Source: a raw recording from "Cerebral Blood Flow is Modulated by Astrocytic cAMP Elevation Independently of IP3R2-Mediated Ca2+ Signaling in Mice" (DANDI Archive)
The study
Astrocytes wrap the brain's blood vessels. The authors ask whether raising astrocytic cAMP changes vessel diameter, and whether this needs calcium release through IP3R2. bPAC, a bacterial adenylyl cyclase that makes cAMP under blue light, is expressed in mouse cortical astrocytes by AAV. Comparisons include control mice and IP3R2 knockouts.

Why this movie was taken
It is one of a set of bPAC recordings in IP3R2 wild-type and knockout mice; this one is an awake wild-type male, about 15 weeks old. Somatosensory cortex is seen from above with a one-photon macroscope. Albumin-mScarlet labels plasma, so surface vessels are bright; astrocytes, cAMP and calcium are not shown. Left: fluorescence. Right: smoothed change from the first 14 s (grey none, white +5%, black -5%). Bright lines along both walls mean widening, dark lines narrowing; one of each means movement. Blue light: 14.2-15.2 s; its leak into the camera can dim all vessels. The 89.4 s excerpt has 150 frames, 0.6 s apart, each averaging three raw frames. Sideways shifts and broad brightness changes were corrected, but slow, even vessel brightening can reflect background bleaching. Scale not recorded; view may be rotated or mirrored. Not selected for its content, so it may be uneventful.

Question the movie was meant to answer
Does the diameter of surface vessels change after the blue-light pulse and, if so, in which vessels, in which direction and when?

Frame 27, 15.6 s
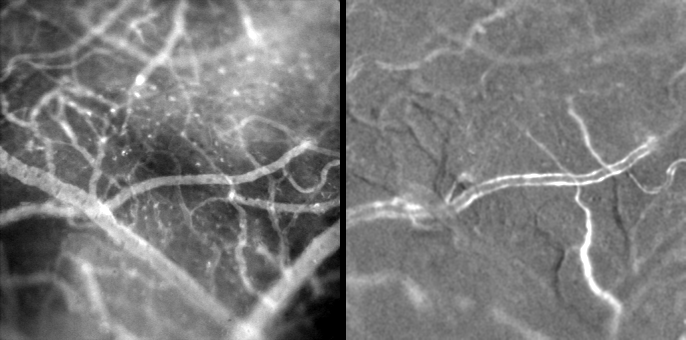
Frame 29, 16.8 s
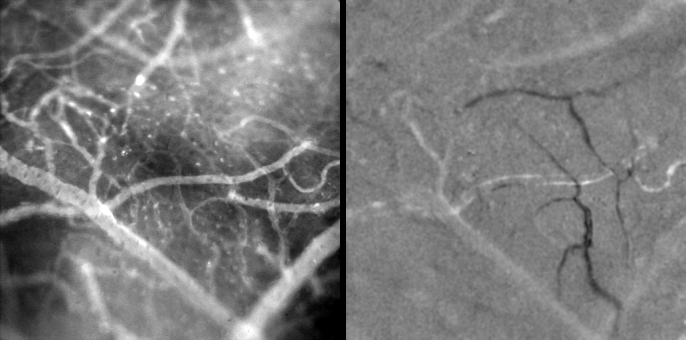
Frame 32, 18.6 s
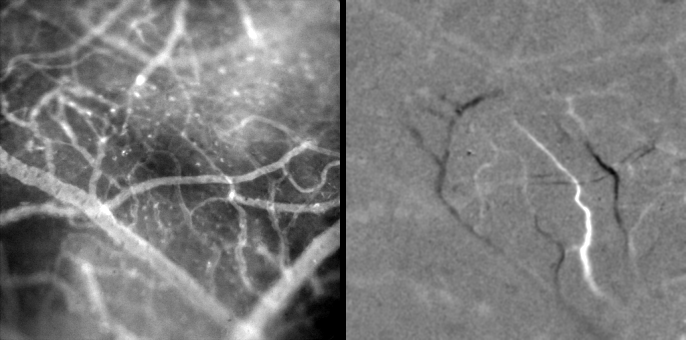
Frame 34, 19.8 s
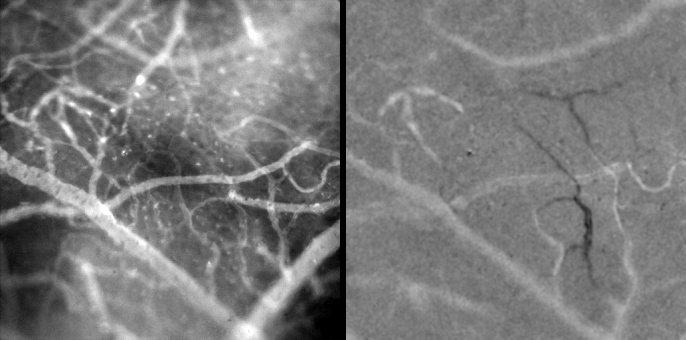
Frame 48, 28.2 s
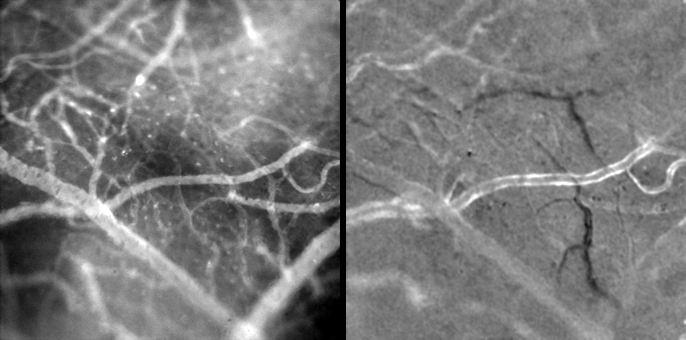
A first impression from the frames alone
Three large dilations follow the pulse, each collapsing into constriction, then the series stops. Frames: paired bright walls peak at 15.6, 28.8 and 40.2 s (notes: about 16, 17 and 21%), about 13 and 11 s apart. Each collapses into paired dark walls. The distant arteriole joins each time. Swings before the pulse are about 4%, and after 48 s they are 7% or less. Knowledge: vasomotion and arousal can both drive such swings. Inference: the light, a startle or a cAMP rise may have enlarged or phase-reset slow vasomotion without setting a new calibre. A mean diameter averaged over time would hide this. The 14 s baseline holds at most one cycle of this length, and tissue movement accompanies or precedes each large rise, so light need not be the cause.

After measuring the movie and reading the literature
Brain artery swells with each small tissue shift
In one awake mouse a surface brain artery swelled briefly by 16 to 20% three times after a flash of blue light, and all three swellings came with a small shift of the brain tissue, so startle or body movement, which was not recorded, is a likelier cause than the flash resetting a slow vessel rhythm.

What cannot be tested comes first: behaviour was not recorded, there is no opsin-free or sham-light movie, and the clip holds one pulse and 14 s of baseline. The cause below is inferred.

The artery does what the first reader said, three times out of three. It widens by 15.7, 16.2 and 19.8% at 15.6, 28.8 and 40.2 s, against 4% swings before the pulse and under 7% after 48 s, and its continuation and a distant arteriole join. Image shifts and light leak do not create this, and averaging would only blunt it. The excerpt, 450 of 1600 raw frames, could however make a passing cluster look like a unique series that stops. The constrictions (-4.5 to -6.6%) barely exceed ordinary later troughs (-5.8%).

An enlarged or phase-reset rhythm is poorly supported. Smaller peaks sit between the large ones, the events broaden rather than fade, and none of five other movies shows a matching train that then stops.

Instead, all three dilations have tissue displacement in the preceding 2.4 s. Displacement leads by 0.6 s (r=0.60), also in tissue far from the artery, and a synthetic artery brightening does not mimic it. Across four wild-type movies, one artery each, 8 of 8 dilations above 10% had displacement, one of them borderline. Movement-driven arterial dilation is well described in awake mice.

Several results go against a general rule. In the knockouts only 2 of 9 large dilations had displacement. A second artery in wild-type 403 had four peaks above 10%, with clear displacement only near the last. Only 8 of 14 wild-type displacement bouts were followed by a large dilation. In this movie the artery reached 8.3% at 25.8 s without displacement. A swelling artery might also push tissue.

The tie to light is uneven: 1 of 4 wild-types and 2 of 2 knockouts dilated by over 10% soon after the pulse. The same mouse's other field barely responded, yet reached 10-16% later; one wild-type reached 15.2% just before its pulse.

The nearest paper opened, PMC10487464, reports 17.9% dilation to blue light in opsin-free awake mice and suggests startle. What remains is one animal's instance of known events. I give 70% to arousal- or movement-linked dilation for this series, the first probably startled by the flash; spontaneous clustering is next. Heightened responsiveness after cAMP is not excluded: variability rose in 3 of 6 movies. The source paper could not be opened.

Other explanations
1) Chance grouping of spontaneous dilations, including the first: about 12%; 433 shows large dilations mostly without displacement, so such events need no visible movement; not testable with one trial. 2) Astrocytic cAMP from bPAC: about 8%. For: 2 of 2 knockouts also dilate after light, more slowly (16.8-18 s). Against: 0 of 3 other wild-types do; here the first peak is gone by 17.4 s. Needs opsin-free control. 3) Light enlarges or phase-resets slow vasomotion (reader's view): about 5%. Tests needed are many trials and long baseline, not available. Against: smaller peaks between, widening not fading events, 0 of 5 matching trains. For: diameter SD rose from 1.9 to 6.6 during 14.4-41.4 s here and in both knockouts. 4) Direct blue-light relaxation of artery muscle: about 4% for the series; could help the first peak (PMC5290324) but not 28.8 and 40.2 s. 5) Artefact of movement, leak or focus: about 1%; paired walls widen and synthetic shift and leak do not reproduce it.

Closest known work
PMC10487464 (opened) is nearest: same plasma label (liver-made albumin-mScarlet), awake, thinned skull, macroscope, blue LED. Opsin-free controls dilate 17.9% (maximum within 10 s), Opto-alpha1AR mice 14.5%; authors suggest sight of the light and startle, and repeated light left 10-min mean diameter and variability unchanged. Differs: 3 s light, other opsin; no individual train with tissue displacement in the passages read. PMC8802326 (opened in passages): twitches, whisking and fidgeting drive arterial dilation within seconds and much of apparent vasomotion; behaviour measured directly. PMC5290324 (opened in passages): blue light alone dilates arterioles, not veins; fibre light. PMC11023696 (opened in passages): repeated visual stimuli entrain vasomotion; not one pulse. PMC6981284 (not opened): air-puff astrocyte Ca2+ and cAMP. PMC13138759 and PMC12604857 (not opened): post-activation constriction. What is left as new: only this one-animal instance.

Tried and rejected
Whole-frame shift and relief showed no events, as expected after alignment; local vessel-masked tiles were needed and pick out the visibly embossed frames 26, 47 and 63. Sharpness dips with the leak in all movies, unused. Venous widths were too noisy for a negative control. Spectra after 36 s are too short to fix a vasomotion period (0.125-0.27 Hz). Arteries were traced by eye, one to three per movie; counts use one per movie and change if 403's artery B is used. Processing and excerpt: the right panel is smoothed and display-clipped at 5%, so widths came from the left panel; averaging three raw frames would blunt, not create, these events; paired-wall widening is not made by alignment or brightness division. Excerpting could create the appearance of a unique series that stops: only 450 of 1600 raw frames are shown, with 14 s of baseline.

